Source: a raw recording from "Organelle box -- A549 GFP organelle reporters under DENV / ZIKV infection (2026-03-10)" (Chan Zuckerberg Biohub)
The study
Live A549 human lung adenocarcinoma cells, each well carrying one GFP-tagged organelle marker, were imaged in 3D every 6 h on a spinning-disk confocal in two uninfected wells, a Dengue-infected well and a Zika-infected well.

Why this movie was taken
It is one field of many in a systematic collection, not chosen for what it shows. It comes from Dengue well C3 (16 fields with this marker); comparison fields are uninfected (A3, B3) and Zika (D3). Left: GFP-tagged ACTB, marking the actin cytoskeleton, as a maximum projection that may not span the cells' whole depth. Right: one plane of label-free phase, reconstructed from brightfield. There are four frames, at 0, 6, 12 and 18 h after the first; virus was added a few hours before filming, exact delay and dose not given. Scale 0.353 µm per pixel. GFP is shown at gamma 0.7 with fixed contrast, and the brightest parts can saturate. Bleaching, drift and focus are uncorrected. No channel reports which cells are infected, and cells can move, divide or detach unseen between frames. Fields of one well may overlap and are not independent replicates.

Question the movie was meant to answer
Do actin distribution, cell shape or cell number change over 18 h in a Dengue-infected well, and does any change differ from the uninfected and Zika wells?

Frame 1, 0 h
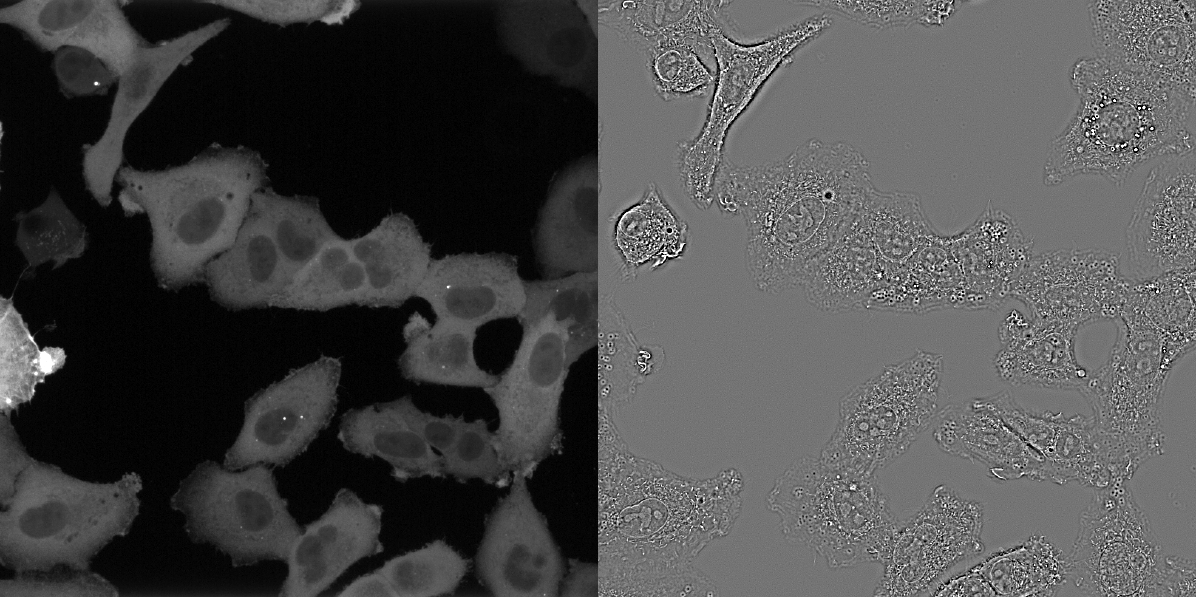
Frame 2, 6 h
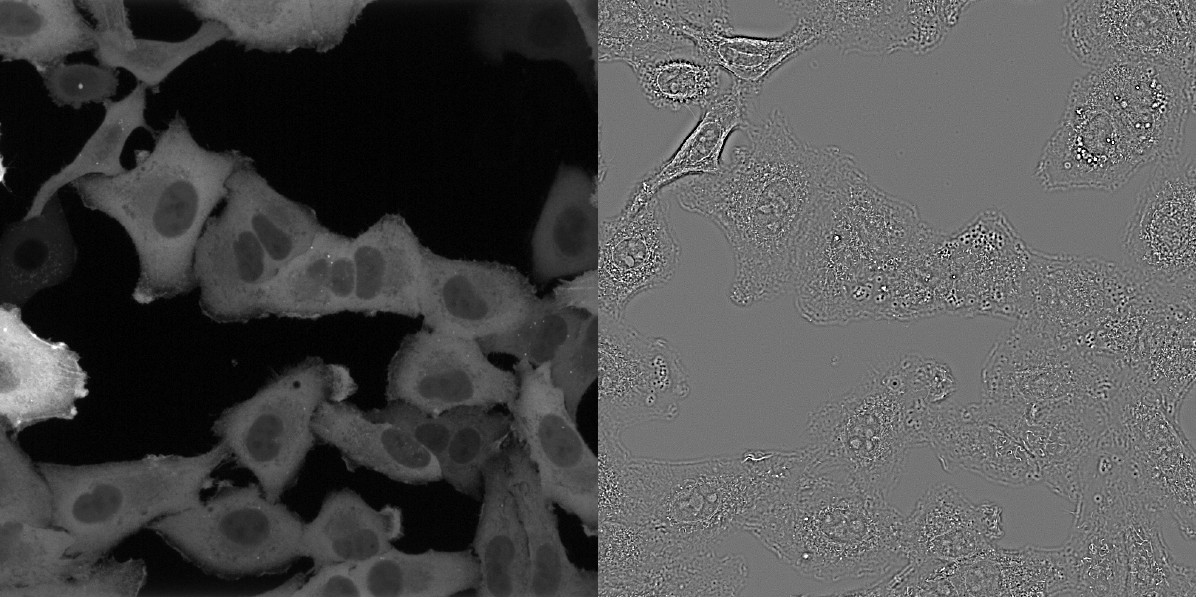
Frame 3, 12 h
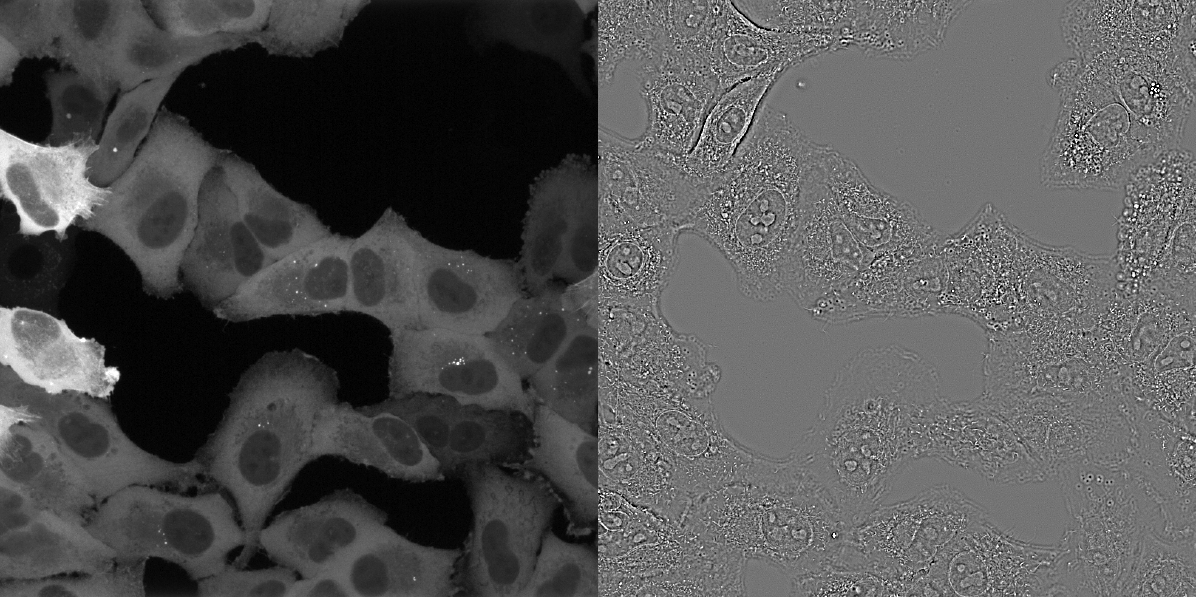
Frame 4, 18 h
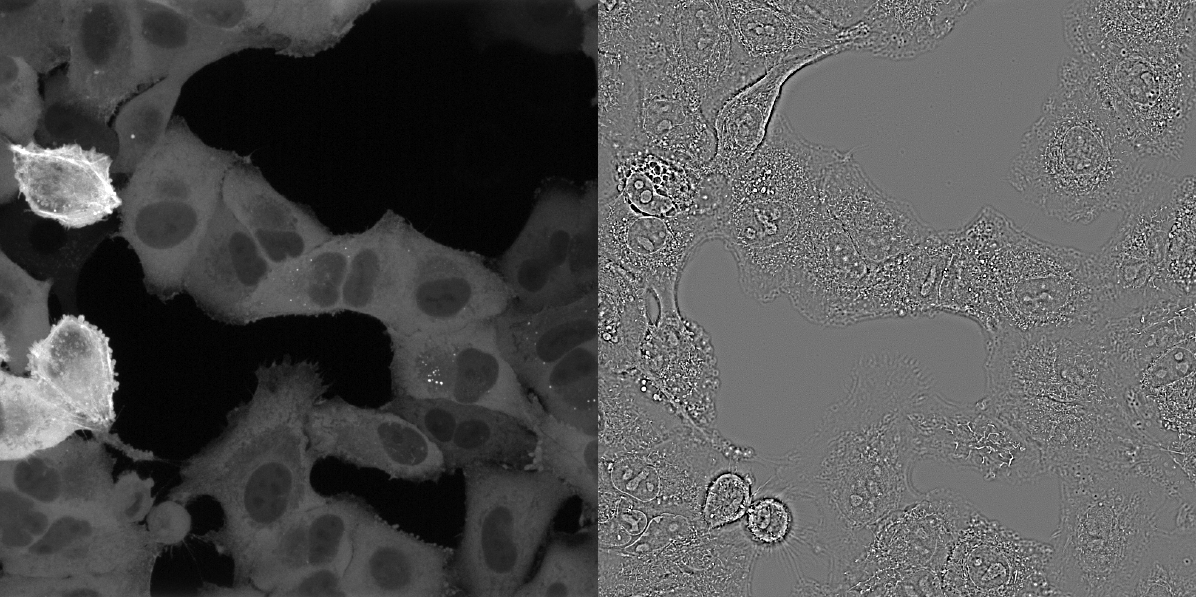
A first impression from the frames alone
Rounded juxtanuclear zones with less ACTB-GFP, one beside a flattened nucleus. Seen: at 18 h the large cell has a small oval zone just above its nucleus that is dimmer in ACTB-GFP than the cytoplasm but less dark than the nucleus. Its neighbour has a rounded, mottled zone against a nucleus that now looks flattened or indented on that side. Fainter juxtanuclear patches are visible at 6 and 12 h, and the neighbour's nucleus was a smoother oval at 0 h. Established: membrane-packed regions exclude cytosolic protein; flaviviruses build perinuclear ER-derived replication compartments and can deform nuclei. Inference: an organelle-packed region may be growing and pressing on the nucleus. A normal Golgi or centrosomal area, an overlapping cell or an out-of-focus nuclear lobe could look the same. The notes scored puncta, edges and cover but not this exclusion pattern, which could be a label-free hint of infected cells.

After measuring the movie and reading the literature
Dim patches beside nuclei: not unique to Dengue
Two cells in a Dengue-exposed well have a rounded patch beside the nucleus with less GFP-actin; such patches also occur in uninfected cells (12 of 131 nucleus sightings), though one other Dengue field had more of them, and denting of nuclei was no commoner with Dengue.

What is missing comes first. No channel shows infection, organelles or DNA, so neither the content of the zones nor their cause could be tested. The frequency comparison, which could be run, came out partly against an ordinary explanation.

Two neighbouring A549 cells in this Dengue-well field each have a rounded area beside the nucleus, dimmer in ACTB-GFP than the cytoplasm and brighter than the nucleus. At 18 h they average 0.75 and 0.68 of the surrounding signal, against 0.55 and 0.46 for the nuclei. They are not saturated. Phase shows granular cytoplasm there and no second nuclear outline, but in one plane only, and the maximum projection could still hide a lobe or a thickness effect.

The growing-and-pressing story holds poorly. One zone of two enlarges from 6 to 18 h. The other spreads and then shrinks to a compact oval beside a nucleus that is never dented. The nucleus said to be a smooth oval at 0 h was already kidney-shaped then, notched on the side where the zone later lies. With labels hidden, dented nuclei were as common in uninfected fields (16/131) as in Dengue fields (13/106, p=1.0).

Zones of this kind do not need virus. They were scored clear in 12 of 131 sightings, in all three uninfected fields from both control wells. So a zone alone cannot mark a cell as infected. Yet they were commoner in the two Dengue fields: 28/106 overall and 13/42 v 2/47 at 12 h, each p=0.001. Most of the excess is from field DENV_3 (19/57), which already had 3/14 at 0 h. The main movie alone (9/49) does not differ reliably (p=0.12), nor does the total when probable zones are included (39/106 v 35/131, p=0.12). Sightings repeat the same cells, the fields share one well, and scoring was not fully blind, so these p values are too optimistic. Four of five measured uninfected zones were also shallower than the two main ones; one was as deep. An automated detector showed no excess but missed a known zone.

The likeliest reading for these two cells remains the normal Golgi-centrosome-endosome region excluding largely diffuse actin, an inference; the Golgi of uninfected human cells compacts and spreads with the cell cycle. A Dengue contribution is open. Flavivirus compartments form growing perinuclear ER masses, and the excess could reflect them or a difference between wells, density or cell clones. Deciding needs more fields and wells, the stacks and dsRNA with Golgi and ER markers. The record reports nothing on this.

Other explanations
1. Dengue ER-derived replication compartment, perhaps enlarging an existing zone: about 20%. For: the excess in Dengue fields, greater depth than most uninfected zones, the neighbour's growing zone, and known biology. Against: uninfected examples; excess mainly one field and partly present at 0 h; one zone shrank; no infection label. Pressing on the nucleus: lower, about 5%, because dents are no commoner with Dengue.
2. Out-of-focus nuclear lobe or micronucleus: about 8%. For: the large cell's zone is smooth and oval, and multilobed nuclei occur here. Against: granules and no nuclear outline there in phase, one plane only.
3. Overlapping cell or cell-thickness effect of the maximum projection: about 7%. For: cells crowd by 12-18 h and the projection may not span the cell. Against: each zone is enclosed by brighter cytoplasm of its own cell.
For the DENV_3 excess itself, well, density or cell-clone differences are untested alternatives.

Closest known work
Nearest: PMC10754076 (passages opened). Live ER imaging in HeLa: Zika, and also Dengue, use perinuclear ER-dense compartments that grow and merge, mostly from 16 h after infection. Same: perinuclear patch growing over hours. Differs: ER marker with known infection. Left as new: only dimming of ACTB-GFP as a readout, and that is not shown to mark infection here.
PMC9640912 (passages opened): live Dengue reporter in U2OS; signal from about 8 h with rising perinuclear ER signal, absent in mock. Differs: it labels infection.
PMC10766649 (passages opened): Zika moves F-actin towards the perinuclear region in fixed cells; opposite in sign to ACTB-GFP dimming, though it stains filaments only.
PMC7290758 (passages opened): in uninfected motile human cells the Golgi is compact by the centrosome in G1 and spreads along the nuclear envelope in S/G2; fits zones that spread or compact without virus, no test of actin exclusion.
PMC3447744 (not opened; abstract): cytomegalovirus gives a kidney-shaped nucleus around a juxtanuclear compartment; different virus, same geometry.
PMC5915449 (not opened; abstract): progressive perinuclear Zika factory in Vero cells.

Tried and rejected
Not possible here: dsRNA/NS3, Golgi, ER or DNA staining; the 3D stacks; the other 14 Dengue fields and most controls (opening limit used).
First scoring of 144 crops at 0 and 18 h gave 13/56 v 8/77 (p=0.056) and 18 h 10/35 v 8/46 (p=0.28). The 15 undisplayed crops were then scored: 18 h became 12/39 v 9/51 (p=0.21). A shuffled set at 12 h, with crops rotated or flipped, was added; it went against a simple no-difference reading, and the conclusion was weakened accordingly. 6 h was not scored.
Zones rose from 1/33 to 9/51 in uninfected (0 to 18 h, p=0.08) and from 3/25 to 12/39 in Dengue (p=0.13); neither rise is established, and the control count at 12 h was only 2/47. No uninfected zone was tracked growing in one cell; four locations were shown over time but cells moved.
One scorer, not fully blind: fields had been viewed first and some cells were recognisable; main-movie counts include the two index cells. Some segmented objects include lobes or non-nuclei.
The automated detector gave Dengue 2/25, 6/34, 7/43, 4/38 v uninfected 1/32, 5/34, 6/48, 8/51 at 0, 6, 12, 18 h, but missed the neighbour's zone, a known positive, so it is not used as a negative. Its largest main-movie hit at 18 h (173 um2) lies around a dim cell overlapped by neighbours.

